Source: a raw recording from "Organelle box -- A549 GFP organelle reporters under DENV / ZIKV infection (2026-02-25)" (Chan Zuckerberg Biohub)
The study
Live A549 human lung adenocarcinoma cells, each well carrying one GFP-tagged organelle marker, were imaged in 3D every 6 h on a spinning-disk confocal, in two uninfected wells, a dengue well and a Zika well. The collection allows organelle markers and cell form to be compared across these conditions.

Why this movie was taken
It is one of nine fields from Zika well D4 with this marker, not chosen for what it shows; fields may overlap and are not independent replicates. Left: GFP-tagged ATP1B3, a plasma membrane marker, in grey. Right: label-free phase, one plane, reconstructed from brightfield. No channel reports which cells are infected. Four frames, at 0, 6, 12 and 18 h after the first; filming began a few hours after virus was added, exact delay and dose not given. 0.352 µm per pixel. GFP is a maximum projection that may not span the cells' whole depth, reduced in size, shown at gamma 0.7 with fixed contrast; the brightest parts can saturate. Bleaching, drift and focus are uncorrected. Cells can move, divide or detach unseen between frames.

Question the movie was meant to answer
In a well given Zika virus, do the distribution and brightness of ATP1B3-GFP, and the shape, number and phase texture of the cells, change over 18 h, or stay as they were?

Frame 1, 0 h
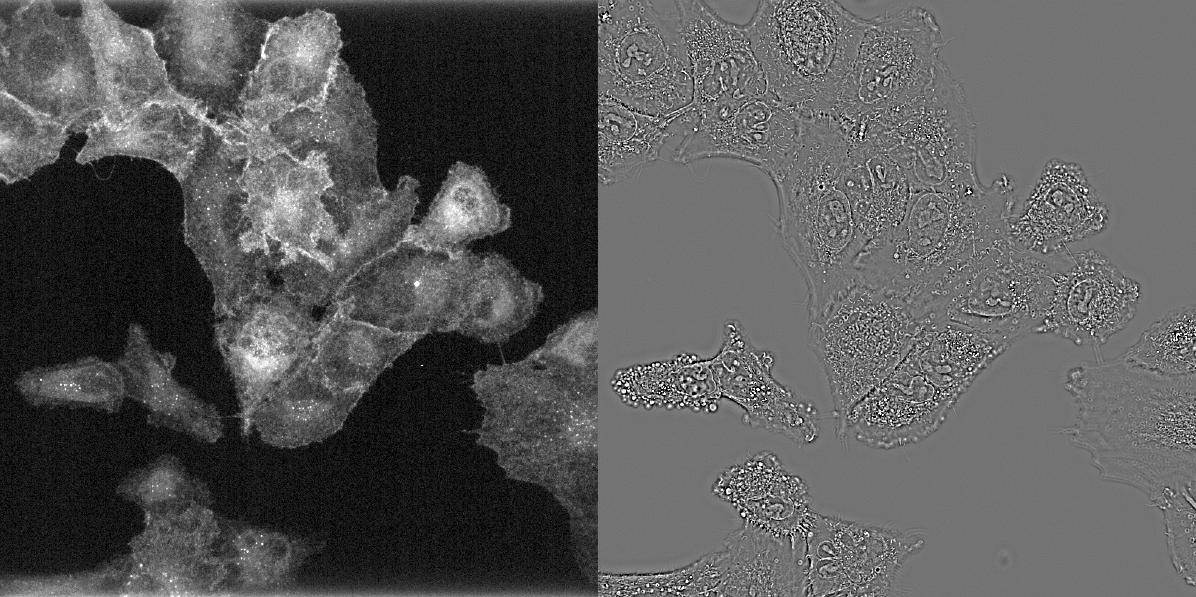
ATP1B3 is the β3 subunit of the Na⁺/K⁺-ATPase. From other work, β subunits help the catalytic α subunit fold, leave the ER and reach the plasma membrane (PMC8192048), where the pump exports three Na⁺ and imports two K⁺ per ATP, sustaining ion gradients and cell volume. The GFP therefore follows the cell surface plus any tagged protein in transit, but not pump activity. Zika virus remodels ER membranes into replication sites and can eventually vacuolate and kill cells, so the experiment asks whether surface traffic, cell shape or survival shifts.

Most cells here are adherent and well spread, forming a cohesive island with smooth or finely ruffled free edges. ATP1B3-GFP outlines them and is brightest along cell-cell borders, where two membranes stand side by side or overlap. Scattered puncta are probably endosomes, lysosomes or secretory carriers, and a few cells have a brighter central pool, which could be Golgi, endosomes or simply thicker cell body. Uninfected fields show the same puncta and diffuse central pools at this time. Brightness differs between neighbours, probably reflecting expression and thickness.

Phase shows intact nuclei with nucleoli. The small detached pair beside the island is packed with coarse, round granules or vacuoles. Uninfected wells hold similarly granular cells, so these granules, perhaps lipid droplets or a stress response, do not mark infection. Virus is already present, so this is not an uninfected baseline.

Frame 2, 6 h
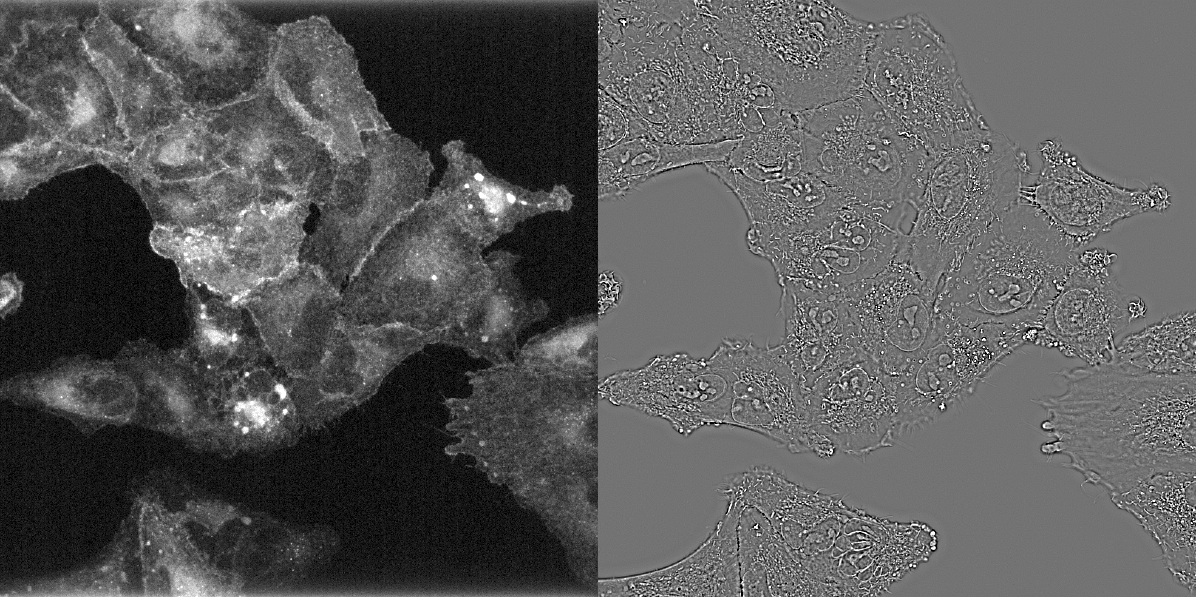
Several cells now hold much of their ATP1B3-GFP inside. It is most intense in three: two at the island's lower tip and one on its opposite margin each have a bright mass beside the nucleus and large round bodies, far bigger than the earlier puncta. Upper-island neighbours have smoother pools, and in one the pool fills a finely textured area cupped by a crescent-shaped nucleus. Uninfected fields show no such masses after the same interval. In other work, Zika packs most of the ER into one compartment beside a nucleus bent to a bean shape (PMC8699624), so pump subunit held in ER-derived membranes is a plausible reading. Golgi, which sits in the same place, endosomes or lysosomes could also hold it. The two lower cells have only faint outlines. They may be daughters of the cell with the bright central pool at 0 h, though no division was seen.

Most neighbours keep labelled borders, so surface delivery has not failed across the field. The cells are motile: the island has rearranged, and the detached pair has apparently spread and joined it, with fewer coarse granules. In the upper island and the lower group, some nuclei are deeply lobed, with nucleoli inside the petals, but there is no widespread rounding or cell loss.

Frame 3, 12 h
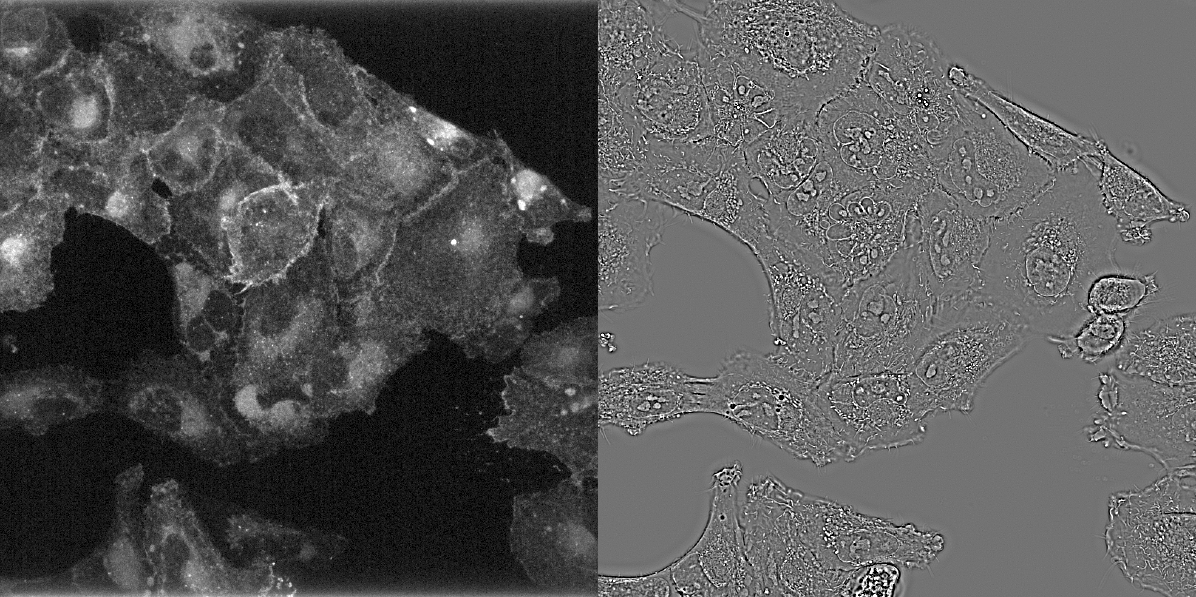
Several cells now gather ATP1B3-GFP into one compact, smooth mass beside the nucleus, clearest in the upper part of the island, with areas up to about 110 µm². At the lower tip the clustered bright bodies have given way to smoother, crescent-like pools, one filling a textured region cupped by a kidney-shaped nucleus. In other work, Zika gathers ER into perinuclear compartments of 50–300 µm² (PMC10754076), and in A549 cells its replication vesicles cluster on one side of the nucleus (PMC13288479). Size, place and nuclear bending fit, and uninfected fields lack such pools, so infection is the leading explanation, though nothing labels virus and Golgi could hold the protein instead. Dark, rounded areas next to the pool in another cell match nuclear lobes with nucleoli in phase.

Typical cell signal has fallen about 37% since 0 h, against 4–13% in three uninfected fields, so bleaching alone is an unlikely cause if illumination was equal. One cell keeps a strongly labelled rim, so surface loss is not uniform. Its petal-like phase pattern has nucleoli inside the petals, so it is a lobed nucleus; lobed nuclei also occur without virus.

Two narrow cells with bright internal pools, joined by strands, sit where one was at 6 h, and a spread cell nearby has become a compact, abutting pair, both probably after unseen divisions. Another neighbour withdrew its edge, leaving membrane specks behind. A dense, rounded cell in the lower group could be dividing or dying. Most cells remain attached.

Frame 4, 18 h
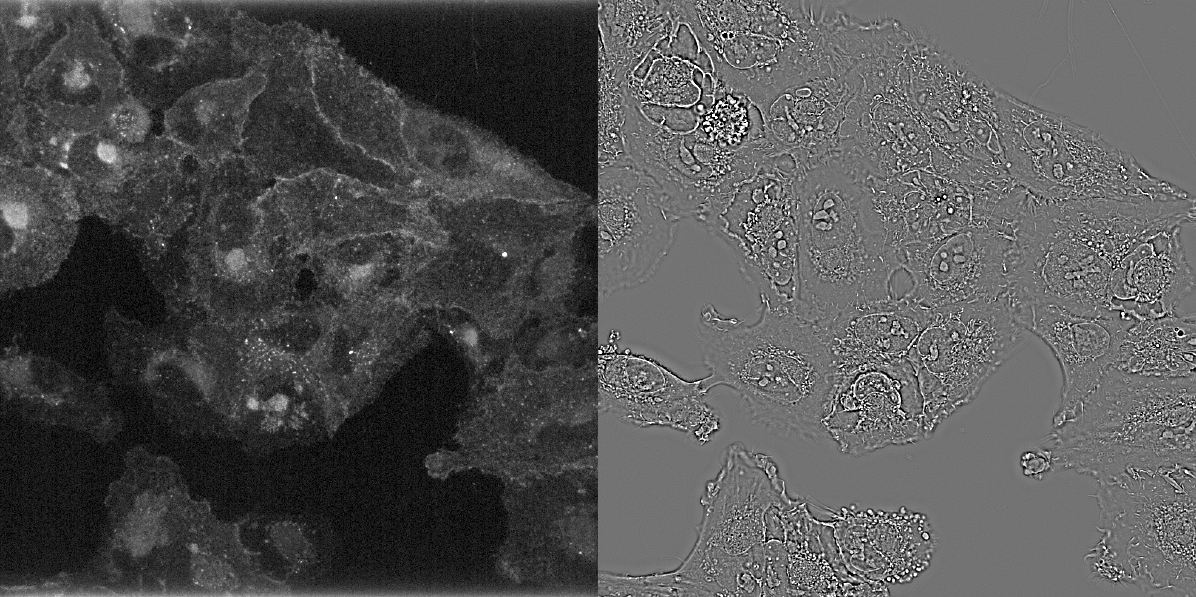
ATP1B3-GFP is still collecting inside some cells. Compact masses beside nuclei persist in the upper island, and one stands out in a central cell. At the lower tip the smooth crescents have given way to smaller, lobed bodies, so the 12 h pools were not a settled end state. A neighbouring cell now has many fine puncta, probably endosomes, lysosomes or carriers.

In an upper cell and at the lower tip, pools coincide with a rounded, textured region ringed by smooth, curved lobes in phase. At the lower tip the curved lobe holds nucleolus-like bodies, so the compartment is probably bending the nucleus further; in the upper cell the sharper-edged lobes could be nuclear lobes or vacuoles. A nucleus bent around a membrane-rich compartment fits Zika's known ER remodelling, but infection is unconfirmed cell by cell. A compact, densely granular body in the upper island, and a blebbed cell in the lower group, suggest local stress or death.

Thin labelled borders remain, though dimmer. Typical cell signal is now about 56% below its start, against 9–26% in three uninfected fields. The summed signal has also fallen, by about 39%, while it rose in those fields, so neither bleaching nor spreading readily explains the loss; lower production, faster degradation or uneven focus could. The strongly rimmed cell is no longer recognisable. The island has met its right-hand neighbours, and most cells stay spread, so there is no widespread collapse by 18 h. Two other Zika fields also have compact pools and dimming, which uninfected fields do not match, so the pattern is associated with the Zika well without proving the cause in any one cell.

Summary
ATP1B3 helps the Na⁺/K⁺-ATPase fold and reach the plasma membrane, so its GFP reports where the subunit sits, not how hard the pump works. At 0 h most cells carried it along their borders, with fine puncta and a few diffuse central pools, as in uninfected wells. By 6 h three cells held it in bright masses and large round bodies beside the nucleus, and upper-island neighbours had smoother pools, one cupped by a crescent-shaped nucleus. By 12 h several cells had compact, smooth pools, and cell signal had dimmed, though one cell kept a strong rim. At 18 h compact pools persisted in several cells, while the lower-tip pools had become smaller, lobed bodies within a strongly bent nucleus. Retention in ER gathered by Zika into one compartment beside a bean-shaped nucleus, as described in other work (PMC8699624), would explain much of this; Golgi, endosomal or lysosomal storage or stress could also contribute. The cells kept moving, probably divided, and mostly stayed attached.

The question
Yes for distribution and brightness, partly for the rest. ATP1B3-GFP moves from mostly borders and puncta (0 h) to internal masses (6 h), then compact pools (12 and 18 h). By 18 h, automated detection found 5 compact pools of at least 50 µm² here and 8 and 14 in two other Zika fields, against 1 in each of three uninfected fields. Typical cell signal falls about 56% here and 43–44% in the other Zika fields, against 9–26% in uninfected ones; summed signal here falls too, so bleaching and spreading do not readily account for it, though focus is uncorrected. Nuclei bent around textured regions appear from 6 h and are most marked at 18 h; lobed nuclei alone, and granular cells, also occur without virus. Shape changes mainly reflect motility, spreading, probable division and a few compact or blebbed cells. Cell number cannot be followed reliably, but there is no widespread loss. The changes go with the Zika well; with one Zika well and no infection marker, virus is the likely but unproven cause.

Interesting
1. Rounded, textured regions cupped by bent nuclei coincide with GFP pools, in an upper-island cell at 6 h, at the lower tip at 12 and 18 h, and in another upper cell at 18 h; a similar region near the right side has only a faint pool. It could be a viral ER compartment indenting the nucleus, or an enlarged Golgi area, and some sharp-edged lobes at 18 h may be vacuoles. Confidence: good for the structure, moderate for its link to the Zika well, low for its identity. Stain for NS3, double-stranded RNA, ER and Golgi markers and DNA.

2. Internal ATP1B3 at the lower tip goes from beaded bodies (6 h) to crescents (12 h) to lobed bodies (18 h). One compartment may be remodelling, or different cells may occupy the site. Confidence: low. Image every 10 minutes with Golgi, ER and lysosome markers.

3. A retracting right-hand cell leaves GFP-positive specks at 12 h, perhaps retraction-fibre fragments or migrasomes, probably unrelated to virus. Confidence: moderate for membrane residue, low for migrasomes. Test with TSPAN4 labelling and uninfected controls.

